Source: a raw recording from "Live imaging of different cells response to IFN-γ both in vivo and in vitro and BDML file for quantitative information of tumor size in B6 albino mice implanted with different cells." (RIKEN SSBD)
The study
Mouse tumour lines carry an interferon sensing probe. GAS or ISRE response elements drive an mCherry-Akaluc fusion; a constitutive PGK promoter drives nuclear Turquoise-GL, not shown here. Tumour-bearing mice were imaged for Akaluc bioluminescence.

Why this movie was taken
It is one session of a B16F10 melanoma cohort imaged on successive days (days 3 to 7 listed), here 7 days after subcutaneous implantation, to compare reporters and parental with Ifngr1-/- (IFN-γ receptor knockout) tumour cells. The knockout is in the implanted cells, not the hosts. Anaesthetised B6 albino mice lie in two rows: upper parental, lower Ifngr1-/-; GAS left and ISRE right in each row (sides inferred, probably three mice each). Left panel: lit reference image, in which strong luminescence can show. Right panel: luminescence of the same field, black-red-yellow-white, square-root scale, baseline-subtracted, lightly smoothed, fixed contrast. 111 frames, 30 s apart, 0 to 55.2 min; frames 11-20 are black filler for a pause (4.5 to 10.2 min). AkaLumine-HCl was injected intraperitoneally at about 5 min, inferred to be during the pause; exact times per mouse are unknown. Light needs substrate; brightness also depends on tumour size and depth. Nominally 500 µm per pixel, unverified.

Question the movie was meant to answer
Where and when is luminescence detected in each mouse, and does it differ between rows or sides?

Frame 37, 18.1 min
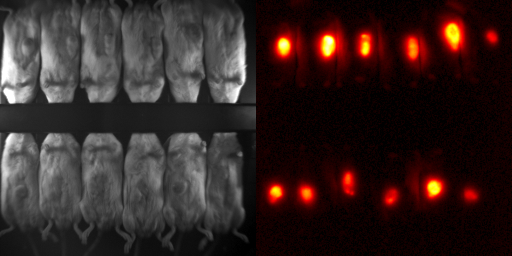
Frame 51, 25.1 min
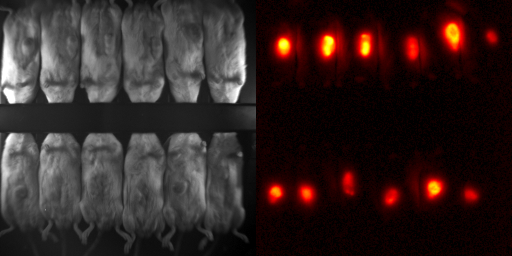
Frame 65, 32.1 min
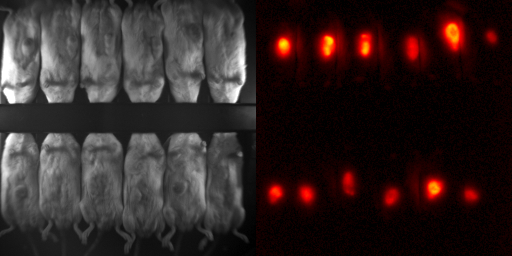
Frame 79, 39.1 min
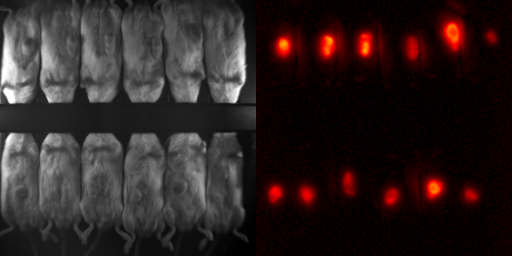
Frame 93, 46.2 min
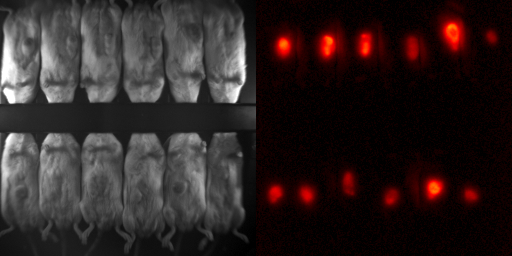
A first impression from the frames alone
One tumour's Akaluc output surges and collapses twice, about 18 min apart, with an abrupt fall each time. Seen: the tumour brightens from 23.6 min to a peak near 26 min, is still bright at 28.1 min, and is far dimmer by 29.6 min. It climbs again from about 40 to 44 min and has fallen clearly by 45.7 min. Both parts swing together while neighbouring tumours mostly keep fading. Established: Akaluc light needs oxygen, ATP and AkaLumine, and promoter-driven enzyme cannot appear and vanish within a minute or two. Inference: a feeding vessel, or that animal's breathing or circulation, gates the whole tumour, opening gradually and closing quickly. Two cycles cannot establish a period.

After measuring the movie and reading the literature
One tumour's light surged and collapsed twice
In one anaesthetised mouse, the light from a melanoma roughly doubled and then lost about 70% of its brightness twice within 25 minutes while most other tumours faded, probably because its blood or oxygen supply was unsteady, although neither was measured.

What cannot be tested comes first: no flow, oxygen or breathing record exists, so the cause is inferred. What is seen is firm.

In the third upper-row mouse on day 7, tumour light rose from 66 to 142 between 23.6 and 26.1 min and fell to 38 by 29.1 min; it rose again from 40 to 98 between 40 and 44 min and fell to 31 by 46.2 min. During each surge 10 of 11 other tumours dimmed. Across five sessions, swings of at least 1.5x up and half down occurred in 2 of 60 tumour-sessions; only this tumour doubled and did so twice. The mouse did not shift, no P3 pixels clipped, the dark strip stayed flat, and reflected glow on the neighbour followed the tumour. If the display were linear rather than square-root, the swings would shrink to 1.3-1.5x but remain. No temporal averaging, smoothing or filler frames could make them. Falls are about twice as steep as rises, over 2-3 min, so 'abrupt' is too strong.

Luciferase enzyme can hardly change in minutes, so supply or optics must. I favour unsteady blood and oxygen supply to this tumour (about 55%). By position, the same mouse was steady on days 3-4, uneven on days 5-6 and extreme on day 7, though other tumours also became less steady with age. The upper part trailed the lower by about 0.7 min in the second surge, but by under one frame in the first, and the lag rests largely on one frame.

Evidence against a purely local cause: two knockout tumours peaked within about 1.5 min of the first surge, one had a small peak near the second, and the neighbouring tumour's detrended trace correlates with this one (r=0.51, p=0.01 uncorrected for 11 comparisons). Several mice also rose together late on day 6. A whole-animal or shared anaesthetic change therefore stays at about 32%. Oxygen and substrate cannot be separated, and two events set no period.

The nearest known result is PMC3723249: imposed ischaemia and release, or nicotinamide, changes tumour luciferase light within minutes. PMC4647875 describes spontaneous oxygenation cycles by MRI. What is left as new is one unprovoked double surge in Akaluc light.

It may matter for the readout. The likely source paper, PMC10511040, used each mouse's session maximum. Here that is the first surge: 142 against 86 before it, or 98 without it. If this mouse was plotted, its inferred-GAS value could be raised by 45-65% for reasons unrelated to interferon. Tests: laser Doppler or photoacoustic oxygenation with breathing recorded, and an oxygen challenge late in the session.

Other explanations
1. Whole-animal change in that mouse, or a shared anaesthetic or gas change to which this mouse was most sensitive, about 32%. For: both tumour parts respond nearly together; K4 and K1 peak near surge 1; on day 6 P3, P4 and P5 rise together at session end (x1.68, 1.60, 1.42). Against: 10 of 11 others fall in each surge; K1 and K4 residuals do not correlate significantly with P3 over the whole session (K1 r=0.43, p=0.07; K4 r=0.14, p=0.56). Breathing cannot be read at 30 s per frame.
2. Irregular AkaLumine delivery alone, about 7%. For: P3 rose late and low. Against: two falls of about 70% in 2-3 min.
3. Local pressure, or blood or skin over the tumour, about 5%. Against: drift 0.2 px or less, side reflection rises too. Pressure would itself act through flow.
4. Camera, display, averaging or splicing, under 1%.
5. New reporter transcription, under 1%: too fast.

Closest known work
Nearest: PMC3723249 (opened, passages): tourniquet dims a U87 xenograft's firefly light within 2 min, release restores it above baseline within 2 min, nicotinamide raises fading light. Same: minutes-scale, flow- and oxygen-dependent tumour light. Differs: imposed, not spontaneous; other enzyme and tumour.
PMC4647875 (opened, passages): MRI of spontaneous tumour deoxyhaemoglobin swings under isoflurane, tumour-specific and systemic; cites 20-60 min cycles. Differs: no light reporter; colorectal xenografts.
PMC3427339 (opened, passages): control firefly light curves rise and fall reproducibly; vascular shutdown dims them. Differs: no spontaneous surges in what was read.
PMC2910476 (abstract only): peak time and tumour quantification.
PMC4406741 (opened, no passage matched; abstract only): anaesthesia affects tumour oxygen and perfusion.
Left as new: one unprovoked double surge in Akaluc light, and its possible effect on a session-maximum readout.

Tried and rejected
Camera or lamp change. Movement. Clipping, duplicate frames. Projection or averaging: none is applied over time in the movie as described; the spatial smoothing cannot create a 30 s-scale change in one tumour. The pause (frames 11-20) precedes both surges. Square-root decoding changes fold sizes, not events. Fixed period: only two events, day 6 irregular. Strictly sudden fall: about twice the rise rate. Earlier claim that the within-tumour lag argues firmly for a local cause: withdrawn, clear in 1 of 2 surges. Core-rim difference in fold maps: not claimed, decoding and blur may contribute.

